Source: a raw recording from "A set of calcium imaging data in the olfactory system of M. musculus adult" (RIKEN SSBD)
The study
In vivo two-photon GCaMP imaging of the adult mouse olfactory system (sensory neuron cell bodies, their axon terminals in glomeruli, and mitral/tufted cells), comparing activity during different nasal airflows and during odors at several dilutions.

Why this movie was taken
It is one of many recordings, not selected for what it shows, and may be uneventful. It shows olfactory bulb mitral/tufted cells (dendrites in glomeruli, inferred) with valeraldehyde 1:1000 and continuous nasal airflow instead of sniff pulses (both inferred from file labels); the odor itself may be pulsed. A companion recording uses periodic airflow, one artificial sniff per 0.6 s. GCaMP variant is not recorded. Both panels show the same 509 x 24 µm strip, 0.66 µm per pixel, enlarged 3x. Top: gray fluorescence, fixed contrast, lightly smoothed. Bottom: dF/F against the mean of 41-46 s, 4 µm blur, detector offset not subtracted: black no change, red +30%, yellow +80%, white +150% or more, blue -25%, cyan -50%. 188 frames, 0.106 s apart, each the mean of 3 scans, cover 41.0-60.8 s of a 315 s recording. Stimulus times are not recorded; the first of six presentations is inferred at about 48 s. No motion or bleaching correction.

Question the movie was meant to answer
Does fluorescence along the strip change around the inferred odor time under continuous airflow and, if so, where, when and in which direction?

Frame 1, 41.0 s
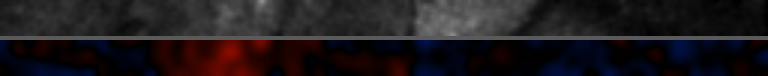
Mitral and tufted cells are the output neurons of the olfactory bulb. Each sends a primary dendrite into one glomerulus, where it receives glutamate from sensory axons that share one odorant receptor, while periglomerular and short-axon cells inhibit the exchange. Firing and synaptic input let calcium into the dendritic tuft, and GCaMP reports that calcium with a lag. Breathing normally packages odor into sniffs, and in other work airflow alone drove sensory axons in about half of glomeruli (reviewed in PMC13116878). Here steady airflow removes that rhythm, so the experiment asks whether valeraldehyde can still change output-cell activity, and in which glomeruli.

About 7 s before the inferred odor, the bulb is not silent. One patch roughly 55 µm wide, a plausible glomerulus, sits about 5-15% above its own 41-46 s mean, while most of the strip stays near baseline. Such local elevation probably reflects spontaneous activity shared by sister cells, which in other work are coupled by gap junctions and glutamate spillover; a slight focus shift could mimic it. Another patch, separated from it by dimmer tissue, has the highest resting fluorescence but no comparable rise, so its brightness probably reflects denser or better-labeled dendrites, or higher resting calcium; its straight edge may be a scan seam rather than a glomerular border.

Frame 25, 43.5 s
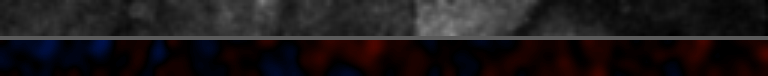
The output cells stay near baseline, with no sustained response. The patch that was raised at 41.0 s has lost most of its excess calcium signal after one frame and all of it by 41.2 s, and it then sits slightly below its mean. It wavers weakly above and below that mean and is close to it at 43.5 s. A brief, shared burst in one glomerulus's dendrites could do this if the GCaMP variant is fast, but a rise this small and short is also what a slight focus shift or noise would give, so the sister-cell explanation is not secure.

The patch with the brightest resting fluorescence is intermittently raised by about 5% between 41.2 and 43.2 s, then returns to baseline. This could be slow spontaneous drive to its dendrites, but the change is barely larger than the flicker elsewhere. Steady airflow is therefore not visibly driving a lasting or strip-wide calcium rise here, and any odor effect must exceed this fluctuation.

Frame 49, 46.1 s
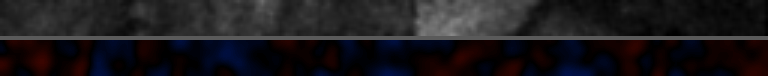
Output-cell calcium still has no lasting change, and by 46.1 s the strip is back to weak, mixed fluctuation around baseline. From 44.1 s the patch bordering the dendrites with the brightest resting fluorescence rises, reaching about 10% at 44.4 s, while that bright neighbor dips by about 5%. The rise is gone by 44.8 s. This is a different patch from the one raised at 41.0 s, which lies on its far side and stays near baseline now.

A rise lasting about half a second across one whole patch fits a brief burst of shared input to sister dendrites, although a single small event could still be a fluctuation. The opposite change next door could suggest lateral inhibition, yet a small focus shift could also do it, and the straight border may be a scan seam, so its sharpness does not establish a glomerular edge.

The patch that was raised at 41.0 s climbs again by about 5-10% at 45.7-45.9 s, then loses that too. None of this repeats every 0.6 s, the beat that pulsed airflow imposes on the companion recording before the odor, as expected if the flow here is steady. These brief excursions come before the inferred odor, so a convincing response should be larger or persist across several frames.

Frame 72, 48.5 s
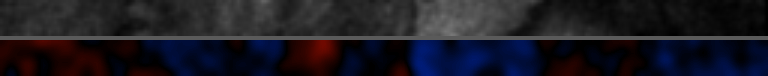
The output cells have no clear odor response yet, although the interval now includes the inferred onset near 48 s. The bordering patch, already seen to rise once, rises again from 46.2 s to about 10% at 46.6 s, loses the rise by 46.9 s, and is raised once more, by 5-8%, for most of 47.8-48.4 s. At 48.5 s only part of it, some 35 µm wide, remains up by about 10%. This repetition before the odor favors recurrent shared input to its sister dendrites over a stimulus effect. The tissue stays in place to within about half a micron, so sideways movement is unlikely, though a small focus change is not excluded.

The dendrites with the brightest resting fluorescence dip at 46.8-47.0 s, rise slightly at 47.2-47.4 s, return to baseline, then dip together by about 7% at 48.5 s. Odor-driven loss of excitation or lateral inhibition could lower their calcium, and the timing fits, but the earlier dip is just as large, so focus or fluctuation is equally plausible. The two patches do not consistently oppose each other, which weakens the earlier inhibition idea. Only persistence of the present dip would point to suppression.

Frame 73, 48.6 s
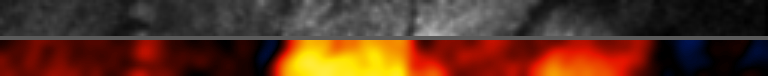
The output cells now show the first change that clearly exceeds their baseline flicker, probably the start of an odor response. Within one 0.106 s frame, the bordering patch goes from near baseline to roughly 60-90% above it across about 85 µm, a plausible glomerular width. A second patch, beyond the dendrites with the brightest resting fluorescence, rises roughly 30-50%, and tissue at the far end past the strongest patch's other neighbor starts up by 10-15%. Receptor-matched sensory axons probably release glutamate onto many sister dendrites together, and calcium enters through synaptic receptors and voltage-gated channels.

The brightest-resting dendrites reverse their dip to a rise of about 20%, so that dip was not sustained suppression. Their smaller response could reflect weaker input, or scattered and out-of-focus light from their neighbors. Tissue borders stay in place while gains differ between patches, which argues against sideways movement or a uniform brightness change. A sudden focus shift remains possible; persistence would favor a real calcium response, though the odor's timing is itself inferred.

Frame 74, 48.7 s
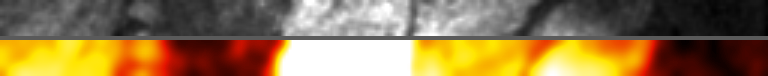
The output cells' calcium rise is growing and spreading to more patches, strengthening the case for an odor response over a brief focus shift. Within 0.1 s, the bordering patch's dendrites climb from roughly 60-90% to at least 150% above baseline, the top of the scale. The patch beyond the brightest-resting dendrites reaches about 80% on average and 115-130% in its core, and a broad patch at the far end, barely raised one frame ago, jumps to roughly 70-100%. Its later rise could reflect weaker or slower sensory drive.

The brightest-resting dendrites are now up about 70-100%, so they probably respond themselves: stray light from neighbors should also reach the dim tissue on the strongest patch's other side, which rises only about 15% outside the edge that touches it. That weaker gap, and the other far end at about 5%, argue for glomerulus-specific input rather than general arousal or airflow. Valeraldehyde probably activates several receptor types at this dilution, driving output cells without sniff pulses. No suppression is visible.

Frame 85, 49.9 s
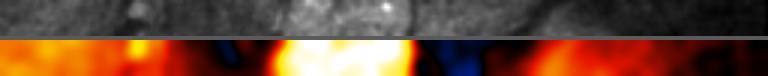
The output cells answer in two waves rather than one sustained rise. Calcium peaks near 48.9 s, partly falls by 49.3 s, peaks again at 49.5 s and drops by 49.9 s. The brightest-resting dendrites fluctuate most completely, from about 100% to 30%, back to about 110%, then to baseline. Their sister-cell input probably arrives in bursts, with inhibition perhaps helping to end each one. The strongest glomerulus stays at the top of the scale until it begins to fade at 49.9 s, but its raw fluorescence falls by roughly 40% between the peaks, so it follows the same two waves.

The far-end patch reaches 150% or more at both peaks, overtaking others that rose sooner. The less responsive regions join too: the once-quiet tissue and the other far end reach about 40% at 49.0 s and 20-30% in the second wave, each time about 0.1-0.2 s after the brightest-resting dendrites peak. That delay suggests weaker, slower drive of their own and not only scattered light, which would arrive without lag.

The peaks are roughly 0.6 s apart, like the companion's artificial sniffs. Pulsed airflow is an unlikely cause, because the companion beats at that rate before the odor and these output cells did not. Pulsed odor delivery, breathing or an intrinsic rhythm could pace the waves. Borders hold still, but focus movement is not excluded.

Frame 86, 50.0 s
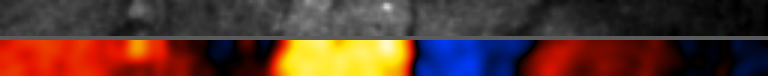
The output cells are leaving their second wave, and one group now falls below its resting level. Within 0.1 s the strongest glomerulus drops from about 140% or more to roughly 80-105%, the far-end patch from about 55% to 30-35%, and the patch beyond the brightest-resting dendrites from about 30% to 15%. Sensory drive is probably pausing while calcium is pumped out.

The brightest-resting dendrites go further, from baseline to about 15% under it and 20% in their core, deeper than their dip before the response. They may have ongoing firing or raised resting calcium that can be taken away, either by periglomerular or short-axon inhibition or because their excitatory input falls below its usual level; this is a guess, and one frame does not establish lasting suppression. The once-quiet tissue changes little, which argues against a strip-wide brightness loss, but not against a focus shift.

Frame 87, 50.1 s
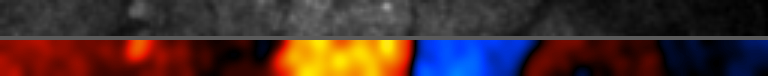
The output cells with the brightest resting fluorescence sink further below baseline, while excitation in the other responding glomeruli keeps fading. Across about 65-70 µm, nearly the whole patch, the dip deepens from roughly 15% to 25%. A third successive frame of decline makes real suppression more likely than flicker. Their sensory axons may now be releasing less glutamate than at rest: in other mice, nearly all suppressed mitral/tufted calcium responses came with reduced glutamate input (PMC8059884). Periglomerular or short-axon cells inhibiting the dendrites directly remain possible. Either way, less calcium enters while pumps keep removing it.

The strongest glomerulus next door is still up about 60-75%, so neighboring channels now carry opposite signals. The far-end patch falls to about 15-20%, and the patch beyond the suppressed dendrites to about 5-10%. The opposite far end also dips slightly, so a small shared loss of focus or brightness may contribute.

A 0.6 s rhythm would put a third peak near now. None appears, so whatever paced the two waves, odor pulses or a rhythm in the animal, has stopped or no longer drives these cells.

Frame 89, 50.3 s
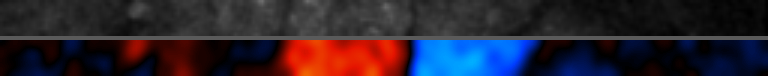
The output cells' excitation is ending almost everywhere, while suppression in the brightest-resting dendrites still deepens, though more slowly. The strongest glomerulus halves its calcium rise in about 0.2 s, from roughly 65% to 30-35%. The far-end patch and the patch beyond the suppressed dendrites return to about baseline, so sensory drive has probably stopped or been shunted by inhibition while pumps clear calcium.

The brightest-resting dendrites reach about 35% below baseline, fairly evenly across their patch. A loss that large implies substantial resting calcium, probably from ongoing firing that has now lost its excitatory drive or is silenced by periglomerular or short-axon cells. Tissue on both sides stays near or above baseline, so the small shared dip I raised earlier can explain only a few percent.

A compact structure about 15 µm wide, perhaps a cell body, stays raised to about 20% after its surroundings settle. Still no third peak appears, consistent with the odor having ended.

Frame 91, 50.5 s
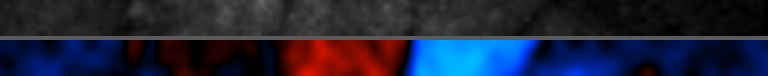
The output cells are settling: excitation keeps decaying while suppression in the brightest-resting dendrites levels off. The strongest glomerulus falls from about 30-35% to 15-20% above baseline, again roughly halving in 0.2 s. That steady decay fits stopped input and calcium clearance with GCaMP unbinding, with no third burst. The compact structure fades too, from about 20% to near baseline.

The suppressed dendrites slip only a few percent further, to just under 40% below baseline, and their raw fluorescence no longer exceeds their neighbors'. Their ongoing firing may now be largely silenced, leaving little calcium to remove, or the loss of drive may have reached a steady level. Lasting several frames at stable borders, this is now hard to call flicker.

Both far ends dip by roughly 5-10%, as does the tissue beyond the suppressed dendrites. Broad weak inhibition or lost spontaneous drive could do this, but so could a slight focus or brightness loss; tissue beside the strongest glomerulus stays near baseline, which argues against uniform dimming.

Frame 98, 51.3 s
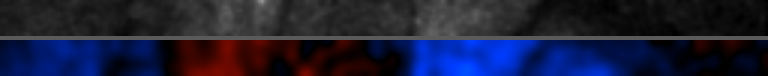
The output cells are returning toward rest, with the two opposite responses ending at different speeds. The strongest glomerulus loses nearly all its remaining calcium rise, from about 15-20% to within a few percent of baseline. This tail is slower than the halving every 0.2 s I described, which suggests lingering weak input or slow calcium clearance.

The suppressed dendrites hold near 37% below baseline until about 50.7 s, then recover steadily to about 20% below, and their raw fluorescence exceeds their neighbors' again. Calcium is re-entering, probably because excitatory drive is returning, or inhibition is waning, and ongoing firing is resuming. They lost this calcium faster than they regain it, so the cause probably relaxes gradually. Bleaching would not reverse this way.

Tissue just beyond them stays about 10-15% low, as does the far end past the once-quiet tissue, at about 10%, while the opposite end nears baseline. The once-quiet tissue beside the strongest glomerulus is raised about 8%, but it wavered on the way, so rebound excitation is unproven.

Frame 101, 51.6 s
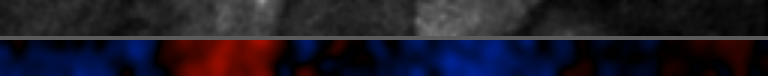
The suppressed output cells regain about half of their remaining calcium deficit, while the once-quiet tissue on the far side of the strongest glomerulus rises above rest. The brightest-resting dendrites go from about 20% to 10% below baseline in two steps, at 51.4 and 51.6 s. Ongoing firing is probably resuming as excitatory drive returns or inhibition wanes. Tissue just beyond them reaches baseline too, so its weak loss may share that cause.

The once-quiet tissue dips to about 4%, then climbs over two frames to 12% on average and 15-20% in its core, across about 75 µm, a plausible glomerular width. This is the patch that was raised at 41.0 s, and it now slightly exceeds its largest pre-odor excursion, about 9% on average. Its sister dendrites could be receiving rebound or delayed input, or another bout of spontaneous activity; how long the rise lasts should help to tell. The strongest glomerulus between these regions stays near baseline, which argues against uniform brightening or spread of its own signal, though a slight focus shift could still contribute.

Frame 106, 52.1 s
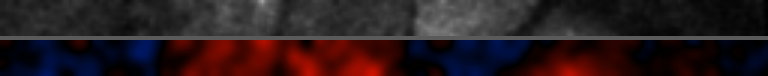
The output cells have largely left the odor response, but two glomeruli that led it now gain a little calcium together. From about 51.8 s, the strongest glomerulus climbs to roughly 13% above baseline and the patch beyond the brightest-resting dendrites to about 7%, with nearly 20% in its core, and both are still raised at 52.1 s. This takes three or four frames, against one or two for the odor-driven jump, and resembles the strongest glomerulus's pre-odor excursions. Spontaneous or airflow-driven sensory input is probably returning; lingering odor is also possible.

The brightest-resting dendrites, lying between them, come within about 2% of baseline at 51.8 s, then stall at 3-5% below, so little of their suppression remains. The far end past the once-quiet tissue also stays slightly low, which argues against uniform brightening but not a focus shift. The once-quiet tissue loses more than half its rise by 51.9 s and regains it by 52.1 s, so its drive fluctuates, whether it is rebound or spontaneous.

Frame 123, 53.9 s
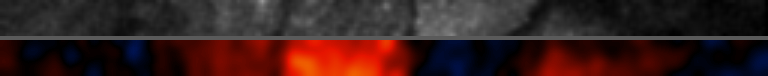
The strongest odor-responding glomerulus has resumed bursting on its own, probably as spontaneous or airflow-driven input to its sister dendrites. Its rise fades almost to baseline by 52.8 s, returns to about 20-25% at 53.1-53.3 s, vanishes by 53.6 s, then reaches about 30% on average and 45% in places at 53.9 s, larger than the pre-odor excursions. The bursts come at uneven intervals, so they do not continue the 0.6 s spacing of the odor waves.

The other odor-responding output cells do not join this last burst: the far-end patch stays near baseline, and the brightest-resting dendrites stay within about 6% of it. That argues against a second odor pulse and favors glomerulus-specific drive, with sister cells perhaps recruiting one another. A local focus shift remains possible.

The patch beyond the brightest-resting dendrites stays about 10% up without following these bursts, which weakens the shared recovery I suggested at 52.1 s. The once-quiet tissue now holds about 10-15% above rest in nearly every frame, above even its largest pre-odor excursion. A slow rebound or lingering odor input explains such a lasting rise better than brief spontaneous bursts, though focus drift could imitate it.

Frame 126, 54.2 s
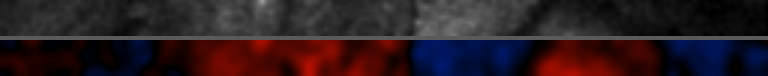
The strongest glomerulus's spontaneous burst is ending. Its sister dendrites hold roughly 30% above baseline at 54.0 s, then fall to about 10% by 54.2 s, about as fast as they lost calcium after the odor. Shared input has probably stopped, leaving pumps to clear calcium. The loss is uneven at 54.1 s, so some dendrites may empty earlier than others, though noise could contribute.

As this burst fades, the brightest-resting dendrites slip from near baseline to about 7% below it, across nearly the whole patch. A faint version of the post-odor sequence, with a neighbor's excitation followed by suppression here, would fit lateral inhibition. However, dips of this size also occurred before the odor, and tissue past the next glomerulus dips by about 5% too, so lost spontaneous drive or a slight focus change is as likely. The patch between these two dips stays up about 10%, and so does the once-quiet tissue, which argues against uniform dimming.

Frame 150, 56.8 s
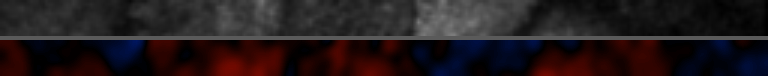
The once-quiet output cells are now the most persistently active along the strip, while the strongest glomerulus manages only one weaker rise. The once-quiet patch reaches about 17% above rest by 54.7 s, and a bright band at its edge, perhaps a cell body or thick dendrite, about 20%. It stays near 15% through 55.5 s, weakens at 55.9 s, recovers at 56.4 s and drops to about 7% by 56.8 s. The strongest glomerulus beside it rises about 15% at 54.9-55.0 s, half the size of its earlier burst, and otherwise stays within about 8% of baseline, so these patches probably receive separate input. Rebound, late odor-related or airflow-driven input are all possible for the slow rise, and focus drift is not excluded.

The brightest-resting dendrites briefly reach about 6% above baseline at 55.1 s, then settle between baseline and 10% below, so nearly all of their post-odor suppression has lifted. Their dip at 55.6-55.8 s comes without a burst next door at that moment and is shared weakly by both far ends, which weakens the lateral-inhibition reading I offered at 54.2 s. The patch beyond them stays 5-10% up.

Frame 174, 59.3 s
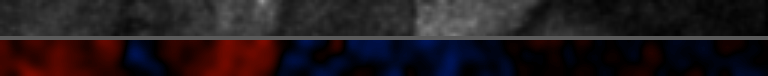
The output cells stay in weak ongoing activity, with the most sustained calcium signal in the once-quiet glomerulus. Its rise does not end with the drop at 56.8 s: it stays at 4-10% through 57.6 s, strengthens to about 12% above rest at 57.9 s and holds near 10% through 59.3 s. A rise this persistent fits slow, renewed shared drive to sister dendrites better than brief bursts. The tissue past it, at that end of the strip, is also up, from a few percent at 57.0 s to about 8% at its highest, while the dim gap between them stays near baseline.

The patch beyond the brightest-resting dendrites stays up about 5-8% until 58.9 s, then nears baseline. The strongest glomerulus rises briefly to about 9% at 57.5 s; by 59.3 s it and the brightest-resting dendrites both sit slightly low, within flicker. With neither glomerulus responding strongly, a second odor response is unlikely. Airflow-driven or slow post-odor input probably sustains the activity, although neighboring regions rising together could also reflect slow tissue tilt or focus drift.

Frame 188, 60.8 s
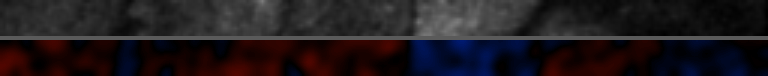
The output cells end the recording near rest, with weak activity that shifts between glomeruli and no second odor response. The once-quiet dendrites lose most of their roughly 10% rise by 59.6 s, then waver at about 3-10%, so the slow drive there is probably waning. The end tissue beside them falls at the same moment, so shared input or focus drift could explain both. The strongest glomerulus and the patch beyond the brightest-resting dendrites rise about 5-8% together at 59.9-60.1 s, then weaken; for the strongest glomerulus this is within its pre-odor flicker. The brightest-resting dendrites waver within about 5% of baseline, so lasting suppression is not shown.

Overall, fluorescence did change near the inferred odor time: several glomeruli rose from 48.6 s in two waves about 0.6 s apart, and one then fell nearly 40% below rest before recovering over one to two seconds. The 0.6 s beat of the companion was absent here before the odor, which supports steady airflow, and the companion shows the same excitation and suppression in the same patches near the same time. Continuous flow therefore probably still permits odor-driven excitation and suppression, but the stimulus time is inferred and two waves cannot establish what paces them.

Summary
Mitral and tufted cells carry odor signals out of the olfactory bulb. Each primary dendrite receives glutamate from receptor-matched sensory axons in one glomerulus, while local interneurons restrain the exchange. GCaMP reports the resulting calcium with a lag.

Before the inferred odor, activity was weak and patchy, mostly within 10% of baseline, and lacked the 0.6 s beat that pulsed airflow imposes on the companion recording. From 48.6 s several glomeruli rose within two frames, the strongest to at least 150% above baseline. Calcium peaked near 48.9 and 49.5 s, with weaker regions about 0.1-0.2 s later, then excitation decayed by 51.3 s. The brightest-resting dendrites rose with both waves, then fell from 49.9 s to nearly 40% below baseline by 50.5 s and recovered over the next one to two seconds, probably as excitatory drive returned or inhibition waned.

Afterward the strongest glomerulus burst alone at 53.2 and 53.9 s. The once-quiet patch, which had flickered at 41.0 s, stayed about 8-13% above rest on average from 51.8 to 60.1 s, and the patch beyond the brightest-resting dendrites about 4-10%. The companion shows a similar slow rise in both patches after its response, so it is probably linked to the odor rather than chance activity or focus drift.

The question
Yes: fluorescence changes near the inferred odor time, differently in each patch. The increase starts at 48.6 s, about 0.6 s after the inferred onset, and at 48.7 s includes the strongest glomerulus, the patches beyond it and one far end, while the once-quiet tissue and the other end change little; both reach about 40% by 49.0 s. By 50.3 s the direction has split: the strongest glomerulus is still up 30-35%, while the brightest-resting dendrites are down about 35%. Borders stable to within about a micron and opposite signs argue against movement or uniform brightness change, though not every focus shift.

The movie answers where, when and which direction clearly. It supports an odor effect under continuous airflow, because the resting rhythm of pulsed flow is missing and the companion repeats the same excitation and suppression in the same patches. Stimulus time and airflow are still inferred, and only one presentation is shown under each airflow.

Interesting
1. One glomerulus's output cells were excited, then suppressed (48.6-51.6 s), in both recordings. Loss of tonic glutamate drive is a strong candidate, since in other mice nearly all suppressed mitral/tufted responses came with reduced glutamate input (PMC8059884); interneuron inhibition is possible. I am confident of the sequence, unsure of the cause. Its straight border may be a scan seam, so apparent neighbors may not touch. Test with a glutamate sensor on the same dendrites, local GABA-receptor block and a full-field structural scan.

2. Two waves came about 0.6 s apart under supposedly steady flow (48.9 and 49.5 s). Pulsed airflow is unlikely, because no such beat was present before the odor; pulsed odor delivery, breathing or an intrinsic rhythm could pace them. I am confident of two peaks, not of a rhythm. Record airflow, odor concentration and breathing, and vary pulse timing.

3. Two kinds of late activity differ. The strongest glomerulus's uneven bursts (53.2 and 53.9 s) have no match in the companion and are probably spontaneous or airflow-driven. The slow rise in the once-quiet patch recurs there and may be rebound or lingering odor input. Confidence is moderate. Test with a calcium-insensitive second fluorophore, odor-free trials, and airflow on and off.

